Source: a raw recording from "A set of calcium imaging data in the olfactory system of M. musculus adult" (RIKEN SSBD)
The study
In vivo two-photon GCaMP imaging of sensory neurons, their axon terminals in the olfactory bulb, and mitral/tufted (M/T) cells. It compares activity during nasal airflow (natural breathing, artificial sniffing or continuous flow) and during odors at several dilutions.

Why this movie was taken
It is one of a series pairing acetophenone or guaiacol with periodic or continuous airflow. Here it is acetophenone 1:100 with periodic airflow, about one artificial sniff per 0.6 s (odor, dilution and airflow are inferred from labels). M/T cells express GCaMP (variant not recorded); that these are dendrites in glomeruli is inferred. Both panels show the same 509 x 24 µm strip, 0.66 µm per displayed pixel. Top: gray fluorescence. Bottom: dF/F against the mean of 47-52 s, blurred: black no change, red +30%, yellow +80%, white +150% or more, blue -25%, cyan -50%. Each of 207 frames averages 3 scans, 0.106 s apart, covering 47.0-68.8 s of a 76 s recording. Odor times are not recorded; onset near 54 s is only an estimate from sampled trials of the series. Motion and bleaching are uncorrected, so tissue shifts can also produce dF/F colors. Nobody chose this recording for its content.

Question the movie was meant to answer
Does fluorescence along the strip change during the odor or with the sniff rhythm, and if so where and when?

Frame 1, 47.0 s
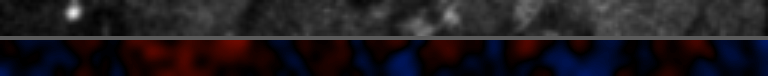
Mitral and tufted (M/T) cells, the output neurons of the olfactory bulb, are being filmed through GCaMP, which brightens as calcium enters active cells. Each normally sends an apical dendrite into one glomerulus, where axons of sensory neurons sharing one odorant receptor excite it, while periglomerular and other interneurons shape or suppress the response. Sensory neurons are also known to respond to airflow itself, partly mechanically, so each artificial sniff can drive M/T cells without odor. The experiment asks how acetophenone adds to or reshapes that rhythm.

The strip is probably still in its pre-odor state, with air pulsing about every 0.6 s. Resting fluorescence is uneven: diffuse neuropil, probably dendritic tufts, is interrupted by a compact bright spot near one end and brighter clumps mid-strip, possibly somata or thick dendrites cut by the focal plane. Calcium-dependent signal is close to baseline, with weak rises and dips in patches. The broadest rise spans roughly 100 µm of neuropil beside the bright spot, about the width of a mouse glomerulus, so it could be one glomerulus caught in a sniff-driven phase. A single frame cannot separate that from noise, tissue movement or bleaching since this early moment; recurrence at the sniff interval would favor airflow-driven activity.

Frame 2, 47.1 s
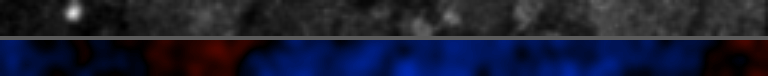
Calcium-dependent fluorescence has slipped slightly below its reference across roughly 300 µm of neuropil, from mid-strip almost to the far end, where a moment ago weak rises and dips were intermixed. Because the reference averages several artificial sniffs, a dip like this could be the trough between air pulses, when sensory drive wanes and M/T dendrites clear calcium, rather than true inhibition. But a drop this broad within 0.1 s is quick for GCaMP, whose decay usually takes hundreds of milliseconds in common variants. A slight axial tissue shift or a change in overall brightness is therefore a serious alternative; the bright spot and mid-strip clumps hold their positions, which argues only against a large sideways shift.

The patch beside the bright spot stays weakly raised, though narrower. Its persistence fits a separate glomerulus with its own timing, as glomeruli are known to differ in sniff phase, but two frames cannot establish that.

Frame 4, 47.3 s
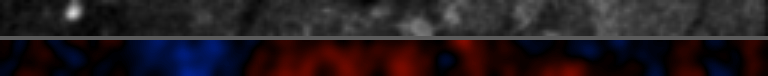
M/T dendrites in two neighbouring stretches of neuropil have swapped states: the patch beside the bright spot has gone from weakly raised to below its reference, while roughly 150 µm of neuropil on its mid-strip side has risen from below to weakly above. The patch fell first, leaving nearly the whole strip low, and the mid-strip rise followed about 0.1 s later. The two zones meet near a dark gap in the resting fluorescence, probably a glomerular border, so this may be two glomeruli driven at different phases of the sniff, as known from other recordings.

Opposite changes weaken a uniform shift in brightness as the explanation. Axial movement remains plausible: it can brighten one structure as it dims another, the patch fell quickly for GCaMP, and fine detail in the mid-strip neuropil sharpened slightly as it rose. The changes are small, so repetition at about 0.6 s remains the test.

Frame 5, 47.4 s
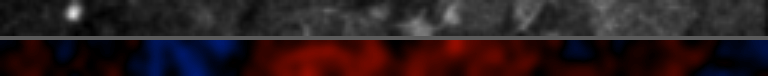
M/T dendrites across mid-strip are holding and slightly strengthening their rise, which now runs almost continuously over about 220 µm at an estimated 10-20% above reference. The neuropil beside the bright spot stays below its reference, though less uniformly. Opposite states that last more than one frame make random noise a weaker explanation, and a rise building over about 0.2 s suits calcium entering dendrites after an air pulse and GCaMP reporting it with a lag. The raised zone is wider than one typical glomerulus, so it probably includes neighbours sharing a sniff phase.

Tissue movement is still a strong rival. The clumps within the raised zone changed outline slightly, and a small dip beside one of them turned into a rise within 0.1 s, as could happen if a structure moved through the focal plane. The far end has meanwhile slipped below reference, so the changes remain regional rather than a uniform brightening.

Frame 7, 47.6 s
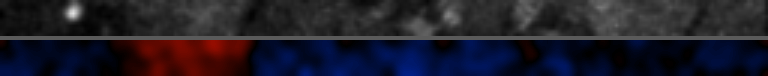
M/T dendrites in the patch beside the bright spot have swung from below reference to roughly 10-15% above it in about 0.2 s, while the mid-strip dendrites have lost their rise and dropped below. The two zones passed through similar, weakly raised levels before parting. The rise fills about 80 µm of neuropil and stops sharply at the dark gap, strengthening the idea of a single glomerulus whose dendrites share receptor input.

This patch was last raised about 0.6 s ago, also as most of the strip was falling, so this is a first return at the sniff interval. It fits two glomerular groups excited at different phases of the airflow cycle, before the estimated odor onset.

One repeat is not proof, and the earlier test was too generous: each air pulse or breath could also move tissue rhythmically. The mid-strip's fast fall, from raised to below reference in 0.2 s, is steep for GCaMP decay and keeps axial movement in play, although the bright spot barely shifts.

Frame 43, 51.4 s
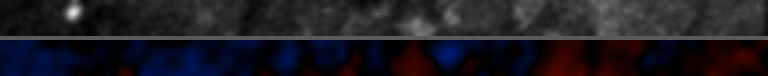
M/T cells are still following the air-pulse rhythm, and nothing suggests that odor has arrived. After several further cycles the same zones alternate at about 0.6 s, mostly within 15% of reference. Mid-strip dendrites rise over 0.1-0.2 s while the patch beside the bright spot stays low, then that patch rises as mid-strip falls. This recurrence makes random noise an unlikely explanation, and in the same field under steady airflow the rhythm is absent, so the air pulses drive it.

The two-group picture was too simple. The patch trails the mid-strip by a little over 0.2 s, and the tissue beyond the far dark border leads it by about 0.2 s, making three phases of one airflow cycle. The block of neuropil near the far end peaks about 0.1 s late in some cycles, including this one, but on average keeps time with the mid-strip. Zones whose phase changes at anatomical borders fit glomeruli with different sniff timing, as known from other recordings.

Sideways tissue movement contributes little, because the rhythm shifts the tissue by less than 0.1 µm. The lower of two neighbouring mid-strip clumps starts each rise slightly before the upper, by about 0.06 s on average, so they share a response with a small delay. Axial movement is not excluded, but it would have to follow glomerular borders.

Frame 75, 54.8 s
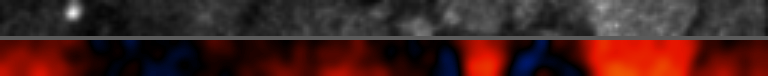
M/T dendrites in a few glomeruli have broken out of the airflow rhythm, probably because acetophenone has reached the nose and is exciting the sensory neurons that feed them. The block of neuropil near the far end began this cycle normally, rising with its neighbors. But as the mid-strip faded, the block held its rise, then climbed to about 33% above reference. A zone about 30 µm wide beside the upper mid-strip clump jumped from near baseline to a similar level in about 0.1 s, and tissue on the outer side of the bright spot rose more moderately, to about 17%.

Both strong responses brighten the resting image within stable borders while the bright spot and clumps stay put, which argues against movement as the main cause. Fixed borders fit receptor-specific input to separate glomeruli.

The patch beside the bright spot shows no odor response yet. Over the last 0.2 s it recovers from about 9% below reference to reference, the rise expected at this phase, so it is probably still answering the air pulse alone.

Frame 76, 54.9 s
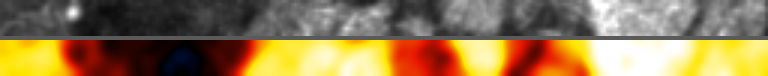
M/T dendrites in most of the strip have now joined the odor response, so the earlier "few glomeruli" were probably only the first to respond. Within about 0.1 s, the far-end block climbs from about 33% to around 145% above reference, while the mid-strip neuropil, tissue outside the bright spot, the narrow zone by the clump and the far edge reach roughly 85-115%. So steep a rise suggests near-synchronous sensory input, as expected when concentrated odor recruits many receptor types, perhaps amplified by excitation among M/T dendrites within each glomerulus.

The bright spot stays put, the borders hold, and the rise far exceeds earlier sniff-linked swings, so movement cannot readily explain it. The weaker rises in the dark gaps may be partly out-of-focus light.

The patch beside the bright spot reaches only about 3% above reference, which rules out uniform brightening. That is an ordinary peak of its airflow rhythm, arriving on time, so its sensory neurons are probably insensitive to acetophenone, or excitation there is being cancelled. Suppression is not yet visible.

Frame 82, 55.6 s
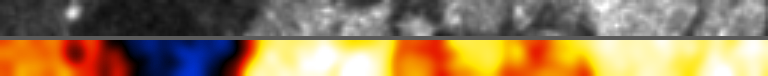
M/T dendrites in the patch beside the bright spot are now probably being suppressed while other glomeruli stay excited. Fluorescence there sinks unevenly over about half a second from near reference to roughly 12% below it in its core, across some 60 µm, with no rise at its usual sniff phase. This slow decline fits GCaMP clearing after firing drops. Interneurons recruited by active glomeruli could do this, or its own sensory axons could be releasing less glutamate; in other mice, suppressed M/T calcium nearly always accompanied reduced glutamate input (PMC8059884). Bleaching is too slow to explain it. Neuropil adjoining the bright spot remains weakly raised, so the patch is less uniform than the single glomerulus suggested earlier.

The odor response is sustained and still follows the sniffs. The far edge and mid-strip fade, then brighten again at 55.6 s, about one sniff after the first surge; the far edge jumps from about 55% to 135% above reference. The far-end block instead peaks early and eases without returning to baseline, while tissue outside the bright spot keeps fading, suggesting glomerulus-specific adaptation or inhibition.

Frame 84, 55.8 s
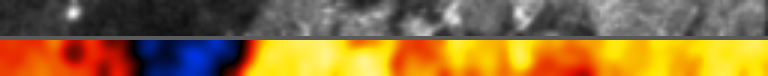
M/T dendrites in the excited glomeruli are partly relaxing between sniffs while the odor response continues. The mid-strip and far-end block fall together from an estimated 120% or more to about 80-100% above reference in 0.2 s, and tissue outside the bright spot fades too. That decline is compatible with GCaMP decay after a burst of input. It stops far above the pre-odor level, so calcium from successive sniffs probably accumulates.

The patch beside the bright spot stays about 13% below reference in its core, although before odor it rose as mid-strip fell. Missing that phase strengthens the case for sustained suppression. Its border on the bright-spot side retreats by a few micrometers as the weakly raised tissue there extends, too little to call recovery.

The upper mid-strip clump and the clump nearer the far-end block brighten as the neighboring neuropil fades, peaking about 0.1 s after the mid-strip. Later-firing cells could do this. No sideways shift of the tissue accompanies it, though a small axial shift cannot be excluded.

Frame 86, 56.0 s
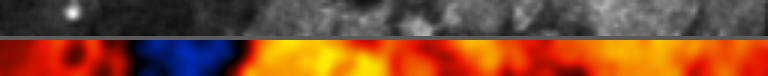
M/T dendrites across the excited glomeruli are sinking further into the trough between sniffs, probably because sensory input has paused and calcium is being cleared. The mid-strip and far-end block ease to roughly 60-70% above reference, while the far edge drops most steeply, from about 90% to 40% in 0.2 s. Their shared direction but different rates fit a common airflow cycle with glomerulus-specific input or inhibition; the far edge's speed also leaves room for a focal shift. The tissue outside the bright spot sinks to about 25%, and lower near the strip's end, continuing its earlier fade.

The mid-strip clumps now dim too. Having brightened late and faded soon after, they could be later-firing cells, but movement remains an alternative.

The patch beside the bright spot stays about 13% below reference within a stable border. Its core does not recover, so suppression still hides or cancels its airflow response.

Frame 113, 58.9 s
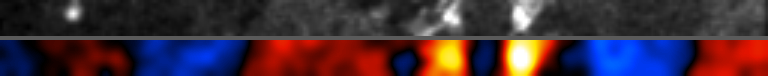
M/T dendrites have moved from broad excitation to a split state: the far-end block, once the strongest responder, is now suppressed. It stays roughly 20-30% below reference across about 70 µm, with little sniff modulation, like the patch beside the bright spot. A flip this deep within fixed borders suggests inhibition following excitation, perhaps with receptor adaptation, rather than movement.

Mid-strip and far-edge dendrites remain sniff-driven, rising within 0.1-0.2 s and fading more slowly. The far edge swings from near reference to about 90% above it, far beyond its pre-odor range, so odor is probably still acting. Because troughs now return near reference, the calcium accumulation suggested earlier has not persisted.

The compact mid-strip structures now peak about 0.1-0.2 s after the neuropil. One stays about 100% or more above reference all cycle. The same late peaks occur in this field when air flows steadily and only the odor is pulsed, making genuine late activity, possibly in tufted-cell somata, likelier than movement.

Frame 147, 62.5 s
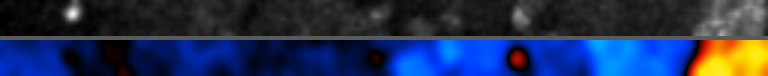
M/T cells have lost their odor-driven pattern, probably because acetophenone stopped near 61 s, about 6 s after its response began. Following the pulse near 60.5 s, the mid-strip, far edge and upper clump fall together and the next odor-driven rise is missing; by 61.2 s all three are about 15-20% below reference. The air pulses probably did not pause, because the patch beside the bright spot keeps peaking every 0.6 s through the gap. The same field under steady airflow also loses its odor response after about 6 s.

Far-edge dendrites resume at 61.3 s more strongly than during odor, now jumping from about 15% to 145% above reference within 0.2 s. Mid-strip dendrites restart weakly and build to about 55%, peaking slightly later. Neither excitation returns under steady airflow, so pulses are needed; odor may have heightened the response to airflow, or some may linger in the nose.

The upper clump now sits about 30% below reference. The other fades over about a second to a compact spot near 15%, perhaps one soma clearing calcium. The far-end block stays suppressed. The patch has partly recovered on its original beat; it now rises with the mid-strip because the mid-strip has shifted by about half a cycle.

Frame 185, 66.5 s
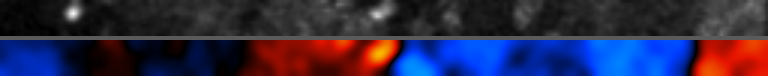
M/T dendrites in the mid-strip neuropil have built a strong response to each air pulse, several seconds after the probable end of odor. They climb from near reference to about 70% above it in 0.2 s, several times their pre-odor swing; their peaks grew from about 55% to nearly 80% by 64.5 s and have held near that level. Relief from inhibition or heightened airflow sensitivity could explain this, as could lingering odor.

Far-edge dendrites still rise slightly earlier, but their peaks have eased from about 145% to 120%. The patch beside the bright spot now rises about 15% above reference. It keeps the beat it had before odor, while the mid-strip stays half a cycle away from its own, which is why they now rise together. The far-end block stays 25-35% below reference, suggesting lasting local inhibition or adaptation, though drift could contribute.

A compact structure at the mid-strip edge brightens with that neuropil, probably a soma or thick dendrite sharing its drive. The clump nearer the far-end block has faded from a compact spot to a diffuse, textured patch, as expected once its leftover calcium cleared.

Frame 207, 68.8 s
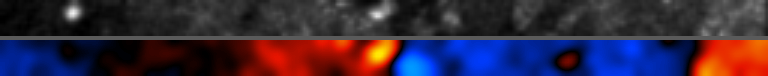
M/T dendrites are still entrained to the air pulses and keep a changed pattern, about 14 s after the odor response began and 8 s after it probably ended. Far-edge dendrites rise first, from near 10% to about 95% above reference in 0.2 s. Mid-strip dendrites follow, peaking near 50% before fading. Both peaks are lower than at 66.5 s, perhaps because lingering odor or post-odor sensitivity is waning. The patch beside the bright spot swings between reference and about 15%, on its original beat; the mid-strip has not returned to its own, so the two still rise together.

The far-end block stays below reference but now follows the sniffs weakly, from about 30% to 10% below. This suggests sensory drive returning beneath lasting suppression.

Just outside the block, on its mid-strip side, a compact spot has begun to brighten with or just after each mid-strip peak, while two textured clumps farther toward mid-strip brighten about 0.2 s earlier and fade. The sequence repeats over several cycles and no sideways shift accompanies it, so differently timed cells are the likelier explanation, though slight axial movement could add to it.

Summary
M/T dendrites collect sensory input within glomeruli, and interneurons can suppress them; GCaMP reports the resulting calcium. From 47.0 to about 54.7 s, neighbouring zones rose and fell at the 0.6 s airflow rhythm, mostly within 15% of reference and at three different phases. The rhythm is absent in the same field under steady airflow, so the air pulses drive it, probably through sensory neurons; sideways tissue movement is negligible.

At 54.8-54.9 s most of the strip brightened abruptly. The far-end block reached about 145%, while the patch beside the bright spot made only its usual small rise and then sank by 12-20%, through inhibition or reduced sensory input. Mid-strip, far edge and clumps stayed modulated by the pulses. By 58.9 s the block was 20-30% below reference, while compact mid-strip structures stayed bright.

Near 61 s the odor-driven activity collapsed together and the clumps switched off, probably because odor ended after about 6 s. The far edge then answered each air pulse more strongly than during odor, and the mid-strip rebuilt to 70-80% by 64.5 s. At 68.8 s both were waning, but the pre-odor pattern had not returned.

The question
Largely answered. Fluorescence changes with the sniff rhythm before, during and after odor: alternating zones at 47.0-47.6 s and 51.4 s, and large pulses at the far edge after 54.9 s. It also changes with the probable odor: broad excitation at 54.9 s, a spared patch suppressed by 55.6 s, a split pattern at 58.9 s and collapse at 60.6-61.2 s. The surge's size, abruptness and fixed borders, and its recurrence in a second acetophenone trial, make a neural response convincing.

Odor times are unrecorded, so onset and offset are inferred from the responses. Slight axial movement leaves the weakest signals uncertain, and no blank-odor trial separates lingering odor from a lasting change in the response to airflow.

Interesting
1. The far-end block changes from strongest responder to lasting suppression. It also does so in a second acetophenone trial and under steady airflow, so I am confident of the reversal, less so of its cause. In other mice, M/T suppression usually accompanied reduced glutamate input (PMC8059884), so adaptation is a strong rival to inhibition. Imaging sensory axon terminals in the same glomeruli, then blocking local inhibition, would separate them.

2. After odor, the mid-strip moves by about 0.3 s, half a cycle, from its earlier airflow phase, and the far edge by about 0.16 s, while the patch keeps its original beat. The patch and mid-strip therefore change from alternating to rising together (61.5-68.8 s). A second acetophenone trial shows the same shifts; a guaiacol trial shows none. I am fairly confident of the timing, provided the air train ran without a reset; a changed balance of excitation and inhibition is a guess. Recorded airflow would test it.

3. After about 61.3 s, air pulses drive the far edge roughly ten times more strongly than before odor, and the mid-strip about three times. The preceding gap is not a delayed air pulse, because the patch keeps its beat through it. Odor left in the nose or heightened airflow sensitivity could explain the gain. Under steady airflow no excitation follows odor. Measuring odor in the nose, flushing it with clean air and omitting single pulses would separate these.

